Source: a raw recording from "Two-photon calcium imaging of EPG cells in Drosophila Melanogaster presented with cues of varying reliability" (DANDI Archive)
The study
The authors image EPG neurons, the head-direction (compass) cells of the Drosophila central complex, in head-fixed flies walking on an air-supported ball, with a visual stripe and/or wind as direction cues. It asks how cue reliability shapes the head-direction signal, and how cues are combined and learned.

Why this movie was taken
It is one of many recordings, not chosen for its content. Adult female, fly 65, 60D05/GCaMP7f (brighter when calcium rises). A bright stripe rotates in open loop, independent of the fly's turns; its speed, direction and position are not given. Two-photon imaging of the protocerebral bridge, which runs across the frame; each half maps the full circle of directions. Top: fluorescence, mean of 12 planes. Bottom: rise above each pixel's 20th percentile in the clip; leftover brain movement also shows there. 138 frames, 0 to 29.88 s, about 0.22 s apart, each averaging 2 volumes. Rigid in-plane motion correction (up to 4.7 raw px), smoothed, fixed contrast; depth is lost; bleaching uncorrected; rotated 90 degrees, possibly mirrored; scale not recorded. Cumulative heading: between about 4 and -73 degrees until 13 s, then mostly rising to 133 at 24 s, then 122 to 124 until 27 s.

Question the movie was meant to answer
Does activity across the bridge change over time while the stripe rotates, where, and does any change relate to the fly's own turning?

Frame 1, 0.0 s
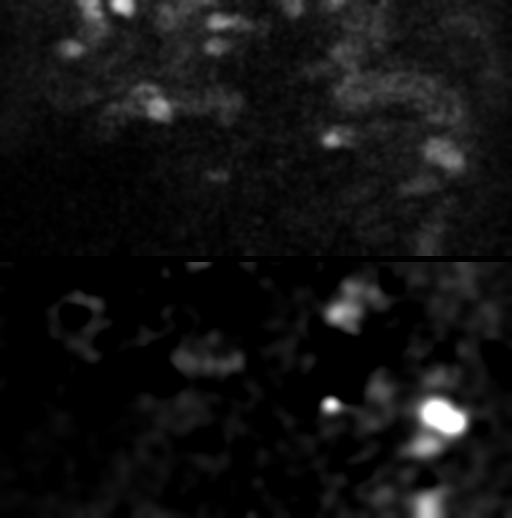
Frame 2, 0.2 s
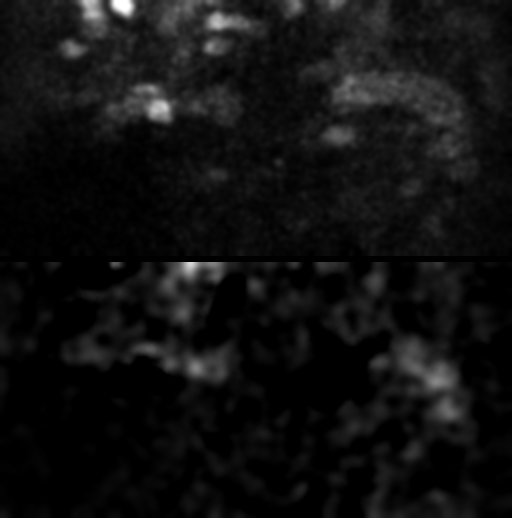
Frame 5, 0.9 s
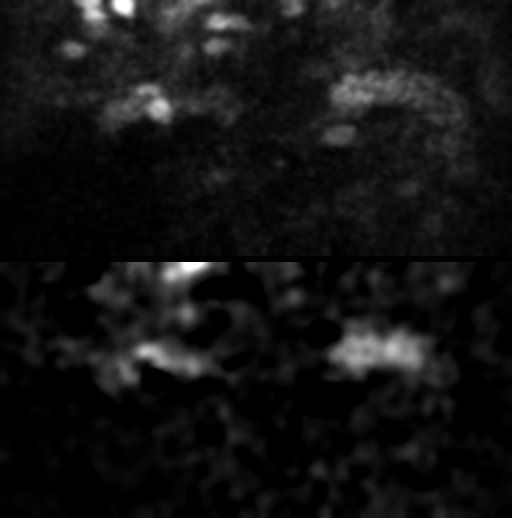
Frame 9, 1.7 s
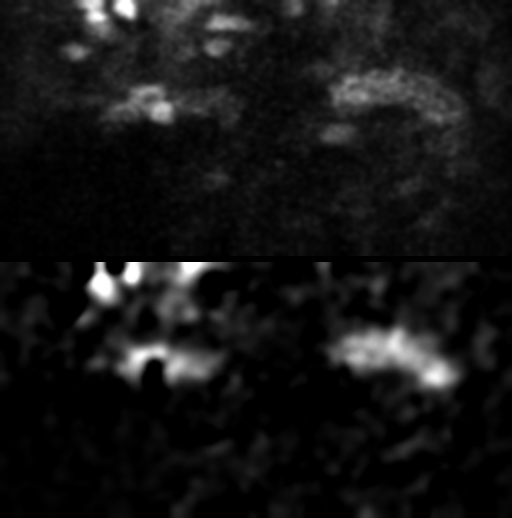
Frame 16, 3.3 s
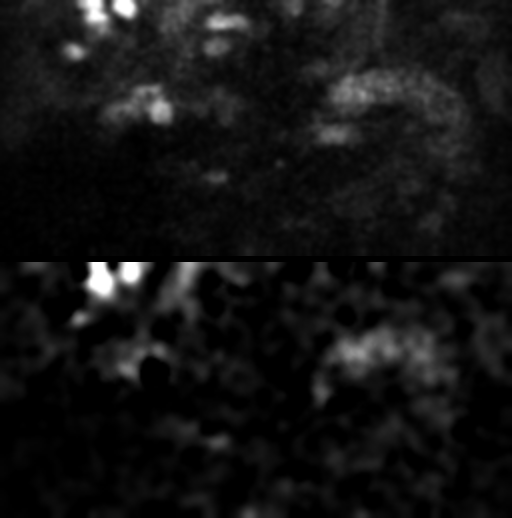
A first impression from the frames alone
The bump's apparent controller changes from the fly's turning to a faster one-way rotation. Seen: until about 9 s the bump swings outward and back, with outward peaks at 2.0, 5.9 and 8.9 s matching heading lows at 2, 6 and 9 s. Later it mostly runs bend to arch to patch, far faster than heading changes (24 degrees from 20 to 23 s). Known: PEN neurons carry self-motion and ring neurons carry plastic visual input to EPGs. Inference: visual weight may have grown within seconds, or slower turning may simply have exposed it. Three early coincidences against once-per-second heading are limited evidence, and the first-second shift occurs with only 4 degrees of net turning.

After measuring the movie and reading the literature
Compass switch from self-turning to stripe: not established
In this 30-second clip the fly's compass signal mirrored its turns early and less clearly later, but it did not settle into a steady one-way rotation, and without the stripe's position we cannot tell whether the stripe gained influence.

Compass neurons in the fly bridge carry a bump of activity that moves when the fly turns and is pulled by landmarks. Here a stripe circled regardless of turning. The first reader saw the bump follow turns for 9 s, then mostly run one way, and suggested visual control may have grown, or slower turning exposed it. The test that would decide, bump against stripe velocity, cannot be run: stripe position is not in the file.

I traced bump phase along both bridge halves. The method finds an unmistakable 187 deg/s rotation in fly 68. In the main movie the halves agree only moderately (coherence 0.66); drift and bleaching are small.

The early part is partly there. Bright outward peaks match 3 of 3 heading lows (shift chance 0.085). The bump moved opposite to 5 of 5 large early turns at lags of 0 and 0.25 s, but 3 of 5 at 0.5 s; later it did so for 1, 3 and 3 of 5. The drop in correlation is nominally significant (p 0.004-0.034), but the split was chosen afterwards and the left half alone does not show reliable early coupling.

The late part is not a sustained one-way rotation. Runs at 19.5-23 s and 27.4-29.7 s are clear, yet the bump parks at 17-19.2 and 25-27.4 s. One-way steps are 61% of 69 late and 59% of 39 early (p 0.49). Each half alone rises by 10 points, in the reader's direction, without significance (p 0.21, 0.28).

Did control change? Undecided. None of 4 other open-loop trials shows the loss significantly, though all lean the same way at one lag. Early turns vary over twice as much, which should expose coupling early, but fixed-weight simulations still give the pattern in only about 1-5% of runs; tripled visual pull gives 4-30%, depending on assumed speed and noise. That favours a change modestly, with guessed parameters. Fitted visual pull is higher late at 8 of 14 candidate stripe velocities, which is no trend. A stripe-rate rhythm grows in the main movie and one fly 62 trial (p 0.08, 0.11), not in fly 68.

What is seen is mixed, intermittent movement in one trial of one fly. The cause is untested. Averaging 12 planes, the cut left half and once-per-second heading could all blur or create part of the contrast. Poor tracking of an open-loop cue through conflict with self-motion is known (PMC9729112), and the source puts restabilisation at minutes. Its Extended Data Fig. 7 uses fixed-speed open-loop blocks but was not available. A spontaneous change within seconds would be new, and is neither shown nor excluded.

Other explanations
1. Visual weight truly grew over about 10 s: 0.20. For: early-late difference p 0.004-0.034; simulations above; 190 deg/s power fraction by thirds 0.021, 0.063, 0.085 (p 0.08) and 0.047, 0.083, 0.217 in fly 62's trial other6 (p 0.11); fitted visual pull rises with uncorrected p 0.04 at +31 and 0.02 at -62 deg/s. Against: pull is higher late at only 8 of 14 candidate velocities, and 2 of 14 at p<0.05 is uncorrected; at +188 it is 48 then 44, at -188 23 then 45 (p 0.10); no change in fly 68 (0.287, 0.244, 0.322); source says restabilisation takes minutes.
2. Measurement or chance: 0.25. For: 9 early steps, result depends on lag, split and bridge half. The averaging could contribute: mean of 12 planes loses depth, the left half is cut, and heading is sampled at 1 s. Two-volume frames (0.22 s) do not alias 188 deg/s (41 deg a frame), and motion and bleaching are small. Against: combined and right-half tests agree at short lags.
3. Stripe started or changed speed near 10 s: 0.05. Not testable here; Methods describe one speed per block.
Stripe speed is unknown: best main-movie spectral peak about 192 deg/s, not significant (band p 0.065, global 0.47). If true, the -60 deg/s run is not direct stripe tracking.

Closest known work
PMC9729112 (opened), nearest: EPG imaging with a cue rotating in open loop at about 18 deg/s. Same: bump rotates with the cue but often tracks poorly, attributed to conflict with self-motion; the cue's influence can increase. Differs: increase follows dopamine-neuron stimulation and lasts over 10 min. Left as new would be a spontaneous increase within seconds, which is not shown here.
PMC12321575 (source, passages opened): cue weighting and learning over minutes; no within-trial open-loop switch found.
PMC5440168 (opened by word search, a check: no match for open loop or conflict; abstract): angular-velocity neurons that update the compass.
PMC4704792 and PMC7753972 are not in the open collection, so earlier open-loop results there are untested.

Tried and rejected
Joint fit of phase to heading gain plus constant rotation: no clear winner for the main movie (best 0.49 at -13 deg/s). Velocity regression over stripe speeds: finds +189 deg/s in fly 68 (R2 0.469, null 95% 0.186) and other6 (0.22 against 0.205); the main movie is below null (0.158 at 231 deg/s against 0.234), so its early/late pulls of 51 and 45 are weak evidence. Locking of outward peaks to 188 deg/s: Rayleigh 0.19 and 0.31, p 0.71 and 0.35. AR(2) surrogates absorb the rhythm they test: fly 68's obvious rotation gets only p 0.08 in band, so nulls there are weak. Closed-loop movie as sign reference: correlation -0.5 to -0.82 before 9 s but n = 6 and p 0.17-0.33, and about +0.2 afterwards in a window spanning the gain inversion; the expected sign is therefore only weakly supported by it.

